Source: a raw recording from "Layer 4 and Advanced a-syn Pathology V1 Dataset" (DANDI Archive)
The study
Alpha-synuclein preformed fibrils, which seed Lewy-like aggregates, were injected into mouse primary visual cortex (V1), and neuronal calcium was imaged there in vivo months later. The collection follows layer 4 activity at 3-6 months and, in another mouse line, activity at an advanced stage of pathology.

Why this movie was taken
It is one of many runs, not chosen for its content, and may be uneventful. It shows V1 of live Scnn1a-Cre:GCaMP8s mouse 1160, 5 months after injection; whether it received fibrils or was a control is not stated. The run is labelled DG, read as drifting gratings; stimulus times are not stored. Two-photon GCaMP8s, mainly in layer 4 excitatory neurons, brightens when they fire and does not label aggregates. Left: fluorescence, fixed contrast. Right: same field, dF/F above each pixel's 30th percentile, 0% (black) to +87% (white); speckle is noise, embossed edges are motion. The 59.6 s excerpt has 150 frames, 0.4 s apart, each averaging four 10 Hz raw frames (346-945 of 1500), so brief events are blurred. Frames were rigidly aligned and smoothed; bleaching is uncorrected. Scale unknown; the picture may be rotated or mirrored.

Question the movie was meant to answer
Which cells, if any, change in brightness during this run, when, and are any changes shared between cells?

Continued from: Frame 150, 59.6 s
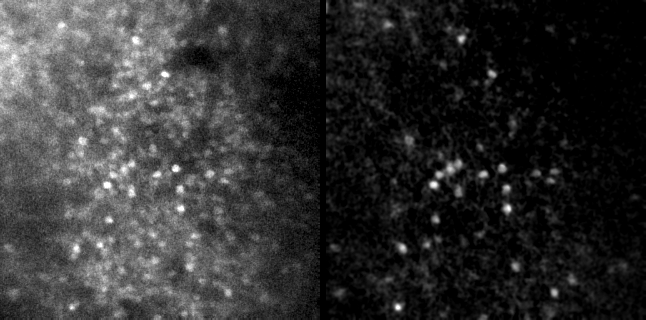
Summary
Layer 4 excitatory neurons receive thalamic visual input. When they fire, calcium enters and GCaMP8s brightens, then pumps and buffers clear the calcium. Over 59.6 s, activity stayed sparse and passed between changing subsets. Neurons joined at different times until 5.6 s, then a small group rose nearly together at 6.0-6.4 s. A left-central cell dominated from 12.4 s and a vessel-side cell at about 16.4 s. A central neuron stayed strongly raised from 22.4 to 28.4 s, probably by repeated firing, before a neighbour took over at 30.0 s, just after a blurred frame. A right-hand neuron from 32.8 s and groups left of and below the vessel from 33.2 s followed, then members quieted at different rates to about 40 s. A neuron at the vessel's upper left margin, also active at 22-26 s, led from about 40.4 to 44.0 s, while a cell left of the vessel stayed raised from 38.4 to about 48 s. A scattered group followed at 44.0-46.4 s. A compact left-central cluster built up from about 52 s and re-formed by 57.2 s, and by 59.2 s the central neuron and several others were active again. Most visible cells never rose strongly.

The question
The movie answers this partly. It clearly shows which cells change and when: for example, the central neuron (22.4-28.4 s; active again from 58.8 s), its right-hand neighbour (30.0 to about 34 s) and the scattered group at 46.4 s. Changes are shared by small groups with overlapping, usually staggered onsets. Only the burst of onsets at 29.2-31.2 s is denser than expected if each cell's activity were shifted randomly in time, and it follows a blurred frame with a lasting change in the pattern of quiet cells, so a small depth change may have contributed. Other groupings, such as 6.0-6.4, 44.0-46.4 and 58.8-59.2 s, could be chance overlap by that test, though it is insensitive to small groups. Cells that rose as the background fell are the firmest evidence of firing. Field-wide rises such as 5.6, 21.6 and 32.4 s brighten all tissue in similar proportion and are not evidence of shared firing. A spontaneous-activity run from another mouse of this line shows similar sparse turnover and similar brightness swings, so neither can be read as visual. Without stimulus times or treatment, neither visual tuning nor an effect of fibrils can be judged.

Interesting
1. Some co-active sets seem to recur. The central neuron and a cell two below it are active together around 23-28 s and again from 58.8 s (correlation about 0.7 over the excerpt), with a weaker lower-left partner both times. A set near the vessel, raised at 0.0 and 46.4 s, is less convincing, because its members otherwise vary independently. This could mean repeated gratings or spontaneously reactivated ensembles. Confidence is moderate for the central pair, low for the rest. Test: compare pairwise correlations with shuffled data, stimulus-aligned and in darkness.

2. Response duration differs widely: a typical elevation lasts about 2 s at half height, but some neurons stay bright for 4-9 s while co-active partners fade sooner. In V1, jGCaMP8s usually falls by half within 0.25 s of a visual stimulus ending [PMC10060165], so long elevations probably mean continued firing. Differences in adaptation, tuning, inhibition or excitability could explain this. Fibril-seeded mice showed raised activity and synchrony in layer 2/3 of somatosensory cortex [PMC8643497], but this mouse's treatment is unknown. Test: faster imaging with spike inference or targeted electrophysiology, comparing fibril and control mice.

3. Overall brightness swings by up to 10-20% within a second, in dim and bright tissue alike, and mostly without loss of cell detail. True blurring is separate and rare (28.8, 38.8, 48.4 and 55.6-56.0 s). The swings could come from the light source or detector, from brain movement, or partly from broad neuropil activity. Confidence in a biological component is low. Test: record running and pupil size with a calcium-independent reference channel.

